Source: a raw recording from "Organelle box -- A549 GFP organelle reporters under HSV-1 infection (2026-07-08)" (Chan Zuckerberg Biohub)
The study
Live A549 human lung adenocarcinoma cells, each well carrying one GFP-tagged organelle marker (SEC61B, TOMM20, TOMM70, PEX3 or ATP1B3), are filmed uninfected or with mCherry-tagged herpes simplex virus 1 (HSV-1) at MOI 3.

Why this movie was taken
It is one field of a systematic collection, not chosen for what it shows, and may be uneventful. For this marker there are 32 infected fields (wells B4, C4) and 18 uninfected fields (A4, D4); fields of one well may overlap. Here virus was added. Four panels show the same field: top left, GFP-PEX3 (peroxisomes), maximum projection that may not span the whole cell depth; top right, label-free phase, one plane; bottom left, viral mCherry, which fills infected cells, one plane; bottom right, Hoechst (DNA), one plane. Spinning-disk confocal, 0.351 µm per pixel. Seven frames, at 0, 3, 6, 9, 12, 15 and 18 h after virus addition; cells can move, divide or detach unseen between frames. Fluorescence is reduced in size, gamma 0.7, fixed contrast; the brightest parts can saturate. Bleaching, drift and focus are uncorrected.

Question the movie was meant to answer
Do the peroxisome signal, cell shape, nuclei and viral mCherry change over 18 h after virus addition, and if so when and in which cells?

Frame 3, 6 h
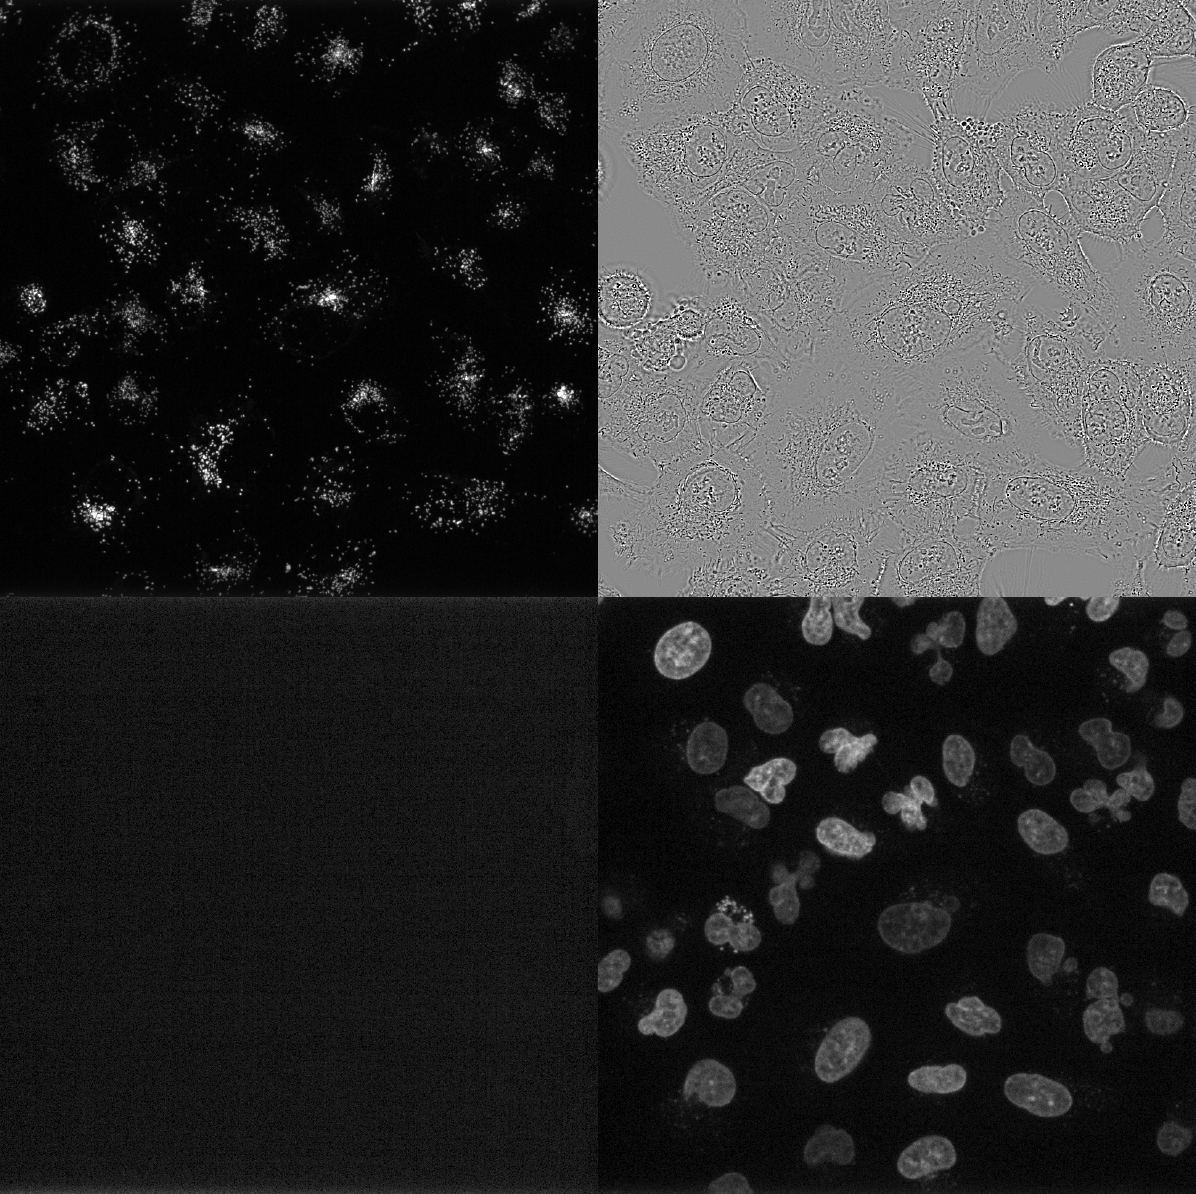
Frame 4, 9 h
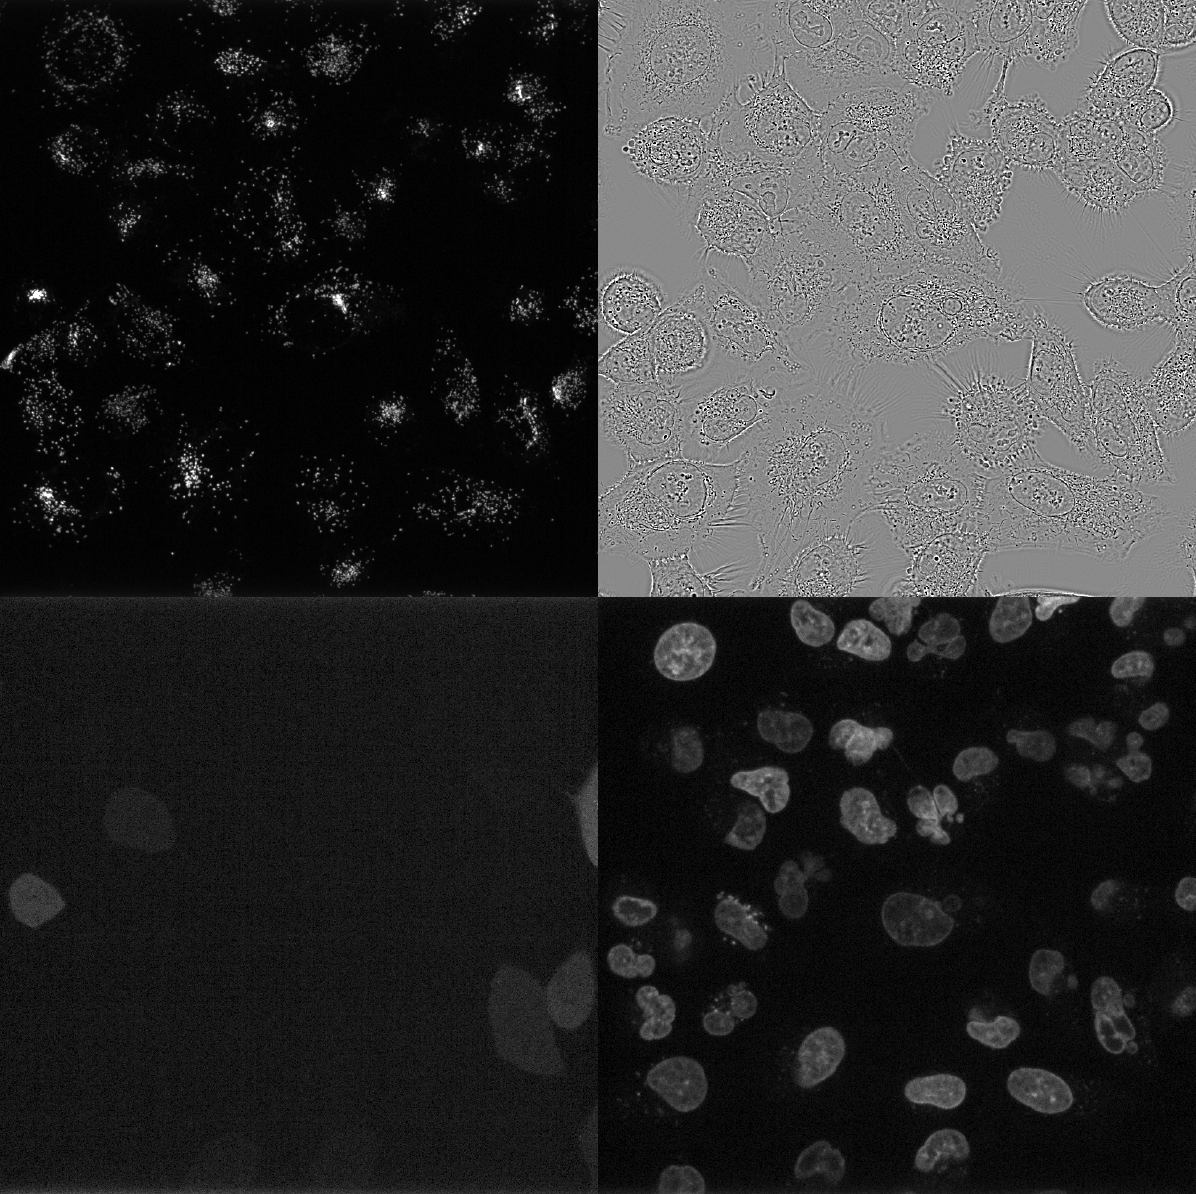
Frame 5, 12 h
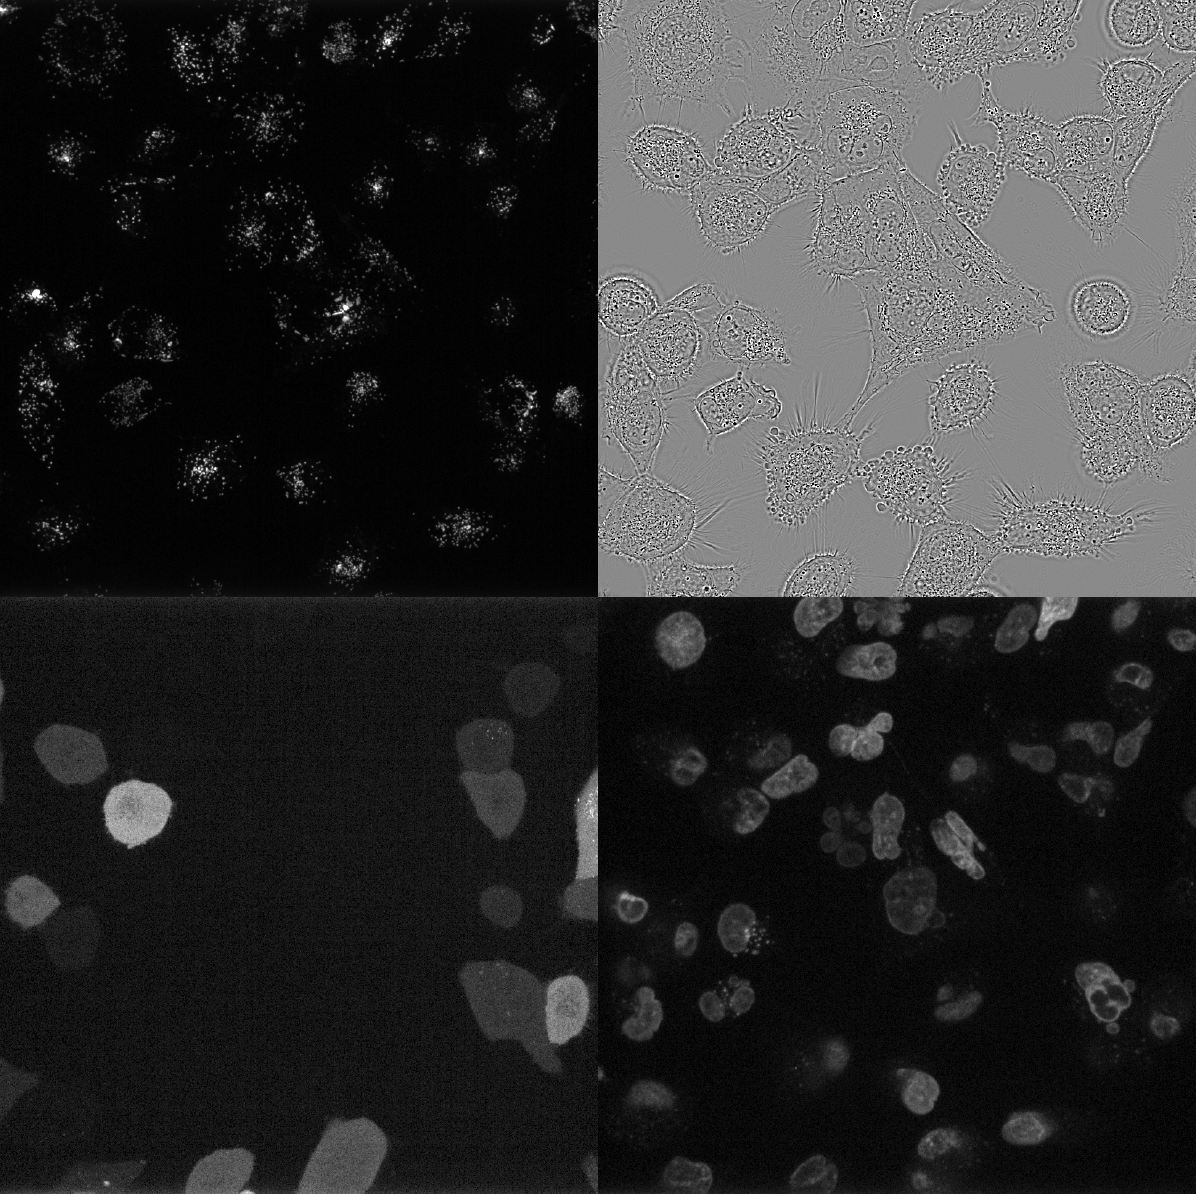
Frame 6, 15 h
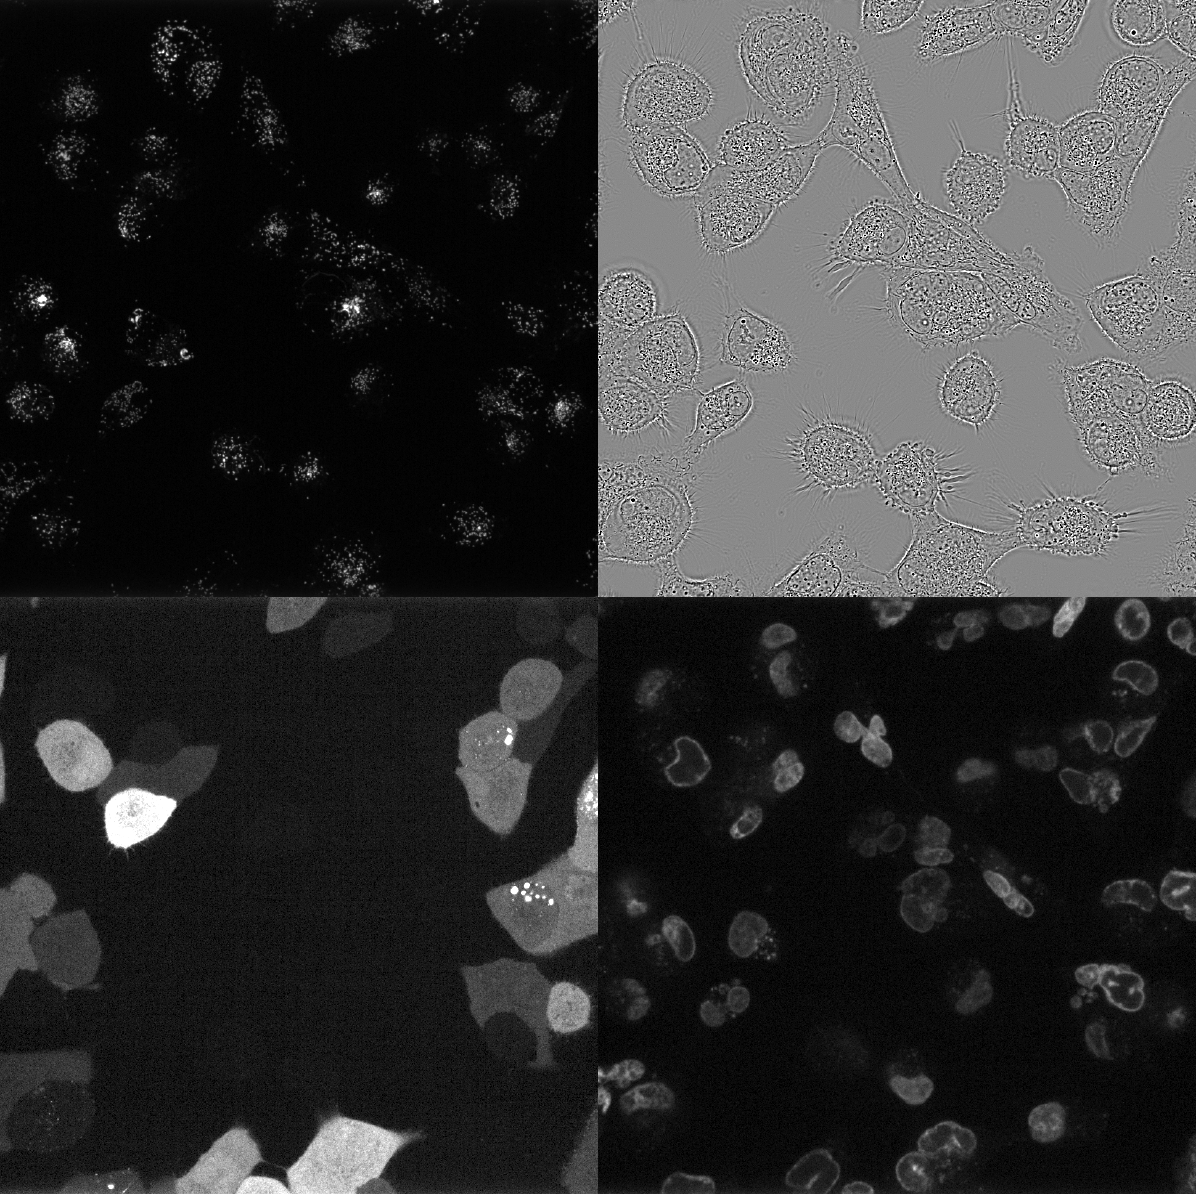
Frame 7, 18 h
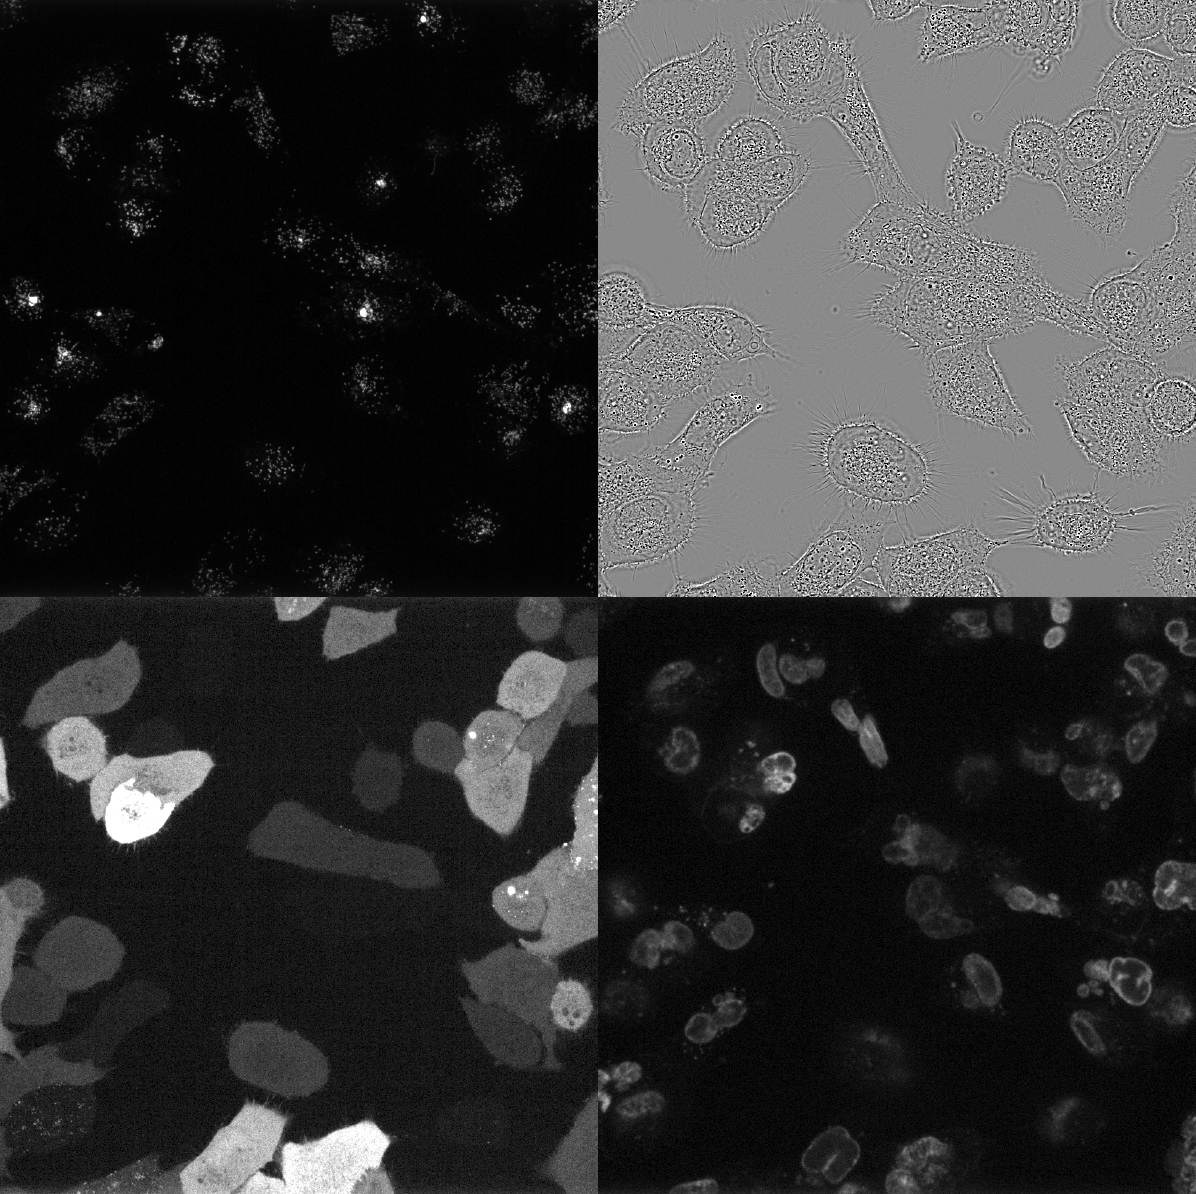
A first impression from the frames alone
PEX3 signal falls before reporter onset and continues falling, opposite to reported HSV-1 peroxisome expansion. The recorded measurements give a dip of about a sixth between 3 and 6 h, before any mCherry, and a fall of about 56% by 18 h, while uninfected fields held or rose. Two other infected fields also lost about half. Possible causes are host shutoff reducing synthesis, pexophagy, cell loss, or thickened cells leaving the projection depth. Whether still-negative cells also lose PEX3 would separate a cell-intrinsic viral effect from a bystander effect.

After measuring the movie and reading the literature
Peroxisome marker fades before viral reporter appears
In three filmed fields of lung cells given herpes simplex virus, projected fluorescence of a peroxisome marker fell to about a third of its start in the cells that could be followed, beginning before the viral reporter was visible, while followed uninfected cells lost about a fifth; the cause is untested.

What is untested comes first: no full-depth stack, second peroxisome marker, synthesis measure, shutoff mutant or inactivated virus is available, so the cause is inference.

What is seen is a fall in projected GFP-PEX3. In the main field it reaches 0.83 of its start at 6 h and 0.38 at 18 h; two fields of the other infected well end at 0.39 and 0.33, three uninfected fields at 0.87, 0.96 and 1.68. Of cells tracked to 18 h, 34 of 36 lost signal, to a median of 0.32 against 0.79 in uninfected cells. Only two wells stand on each side.

Uninfected cells are not a flat baseline. They lose about 30% signal per spot while division holds field totals up, and one control falls to 0.59 per nucleus. In the main field alone the 3-6 h dip is therefore ordinary: 0.80 per nucleus against 0.82 and 0.83 in two controls. Pooling three fields gives 0.77 against 0.96, which makes an early excess loss credible.

Its timing is the interesting part. Infected-well cells without visible mCherry are at 0.70 at 9 h and 0.51 at 12 h, against 0.98 and 0.85; positive cells are at 0.46 and 0.37. Yet the link is not simple: in one field positive cells held more PEX3 than negative ones. Many negative cells turn positive later, so bystander loss cannot be tested. Loss slows between 15 and 18 h in two of three fields.

Could the projection produce this? Partly. Lateral crowding cannot suffice: half-area contraction keeps 84%. Loss through the top of the stack is untested. At 6 h open area is only 4-6%, but later, cells beside gaps lost more in two fields and less in the third. A shared optical or medium effect also stays open: Hoechst falls to about half by 6 h in infected wells, and spot width rises at 12 h in two infected fields.

My best guess, about 45%, is stopped renewal plus turnover. HSV causes vhs-dependent translation shutoff in normal-looking cells before detectable late protein (PMC6070287). Selective degradation is possible but has no direct support.

The contrast with peroxisome expansion is overstated: I saw that claim only second-hand, and a tag's decline does not count organelles. The nearest opened study found unchanged peroxisome size (PMC7948757). The record has no paper. New here is the time course, not its cause.

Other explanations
1. Geometry or projection: rounded cells leaving the projected depth, or overlapping. About 20% as main cause, likely a contributor after 9 h. For: open area 5% to 26% in B4_6; cells beside gaps lost more in B4_6 (9 h .48 vs .75; 12 h .38 vs .54) and C4_11 at 9 h (.29 vs .66) (n 4-6 beside gaps). Against: C4_8 shows the reverse (9 h .64 beside gaps vs .45; 12 h .60 vs .35), C4_11 is equal at 12 h; contracting real spot patterns with maximum merging keeps 92/84/74% at area 0.7/0.5/0.35, versus a net .40 (.32/.79) observed. Depth truncation cannot be tested without stacks; the mitotic rounding control was unusable.
2. Shared optical, medium or well effect, about 20%. For: Hoechst falls earlier and further in infected wells (tracked .49-.53 at 6 h vs .79-.96), background Hoechst also drops there; early per-spot dimming is shared with controls; isolated-spot width rises at 12 h in B4_6 (3.94 to 5.32) and C4_11 (3.95 to 5.27) and stays 4.5-4.7 late in both C4 fields, so late focus or crowding is not excluded; C4_11 PEX3 and Hoechst ratios correlate at 6 h (rho .49, p .01). Against: at 6 h widths are 3.98-4.27 vs 3.65-4.19 in controls; pooled correlation is weak and equal in both groups (.22 vs .21); D4_2 also gives .43 with no such loss. Hoechst is one plane and HSV alters chromatin.
3. Selective PEX3 or peroxisome degradation, about 15%. For: spots per nucleus .62-.80 at 12-15 h in infected fields vs .96-1.52 in controls. Against: no marker of it here; puncta persist in a spread positive C4_8 cell (1 cell); dim spots may just drop below threshold.
4. Cell loss: not the main cause, since nuclear counts change little and tracked cells fall too.
5. Bystander loss in truly uninfected neighbours: cannot tell.

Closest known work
Nearest opened: PMC7948757 (passages): HSV-1 in HFF, catalase-stained peroxisomes; no significant size change over four infection stages, and late clustering possibly due to rounding. Same virus and organelle; differs in fixed cells, marker, and size rather than amount over time. Left as new: a live, per-cell decline of projected GFP-PEX3 in A549, with timing relative to the reporter; not its cause.
PMC6070287 (opened): vhs-dependent translation shutoff before detectable late viral protein, then recovery; no peroxisomes.
PMC9366835 (opened): states HSV-1 increases peroxisome biogenesis, citing earlier work, yet reports about 1.5-fold decrease in ER-peroxisome contact proteins in HSV-1; PEX3 not seen in passages read.
Jean Beltran 2018, Cell Host Microbe (cited): not opened; my id was wrong, so the opposing claim is known only second-hand.
PMC7539533 (opened): HSV-1 temporal proteome in HaCaT; no PEX3 in passages; its tables, unread, may contain it.
PMC7273502 (opened): one peroxisome-fission GO term (MFF, ACOT8), no PEX3.
PMC5320731 (opened): VP16 dampens peroxisomal MAVS signalling.
PMC7925104 (abstract): HSV-1 host shutoff at RNA level. PMC12143549 (abstract): porcine coronavirus drives pexophagy.

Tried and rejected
- Cell loss as main cause.
- Early defocus: 6 h widths similar to controls; late width is not clean.
- Saturation: under 0.12% of pixels, highest early, so it would hide loss rather than create it.
- Lateral overlap alone: 16-26% loss even at strong contraction.
- Mask-based mCherry-positive vs negative areas: phase halo enters the negative mask; taken at face value, negative areas were dimmer.
- 4x4 blocks: cells cross blocks; few stay reporter-free. Block loss did not track mCherry (r -.18, -.15, .01).
- Mitotic rounding control: threshold caught interphase nuclei.
- mCherry outlines: outlines merge or split; some cells gained PEX3 from 12 to 18 h (for example 12.4k to 24.8k in B4_6).
- A specific early dimming of single peroxisomes: isolated-spot brightness falls similarly in controls.

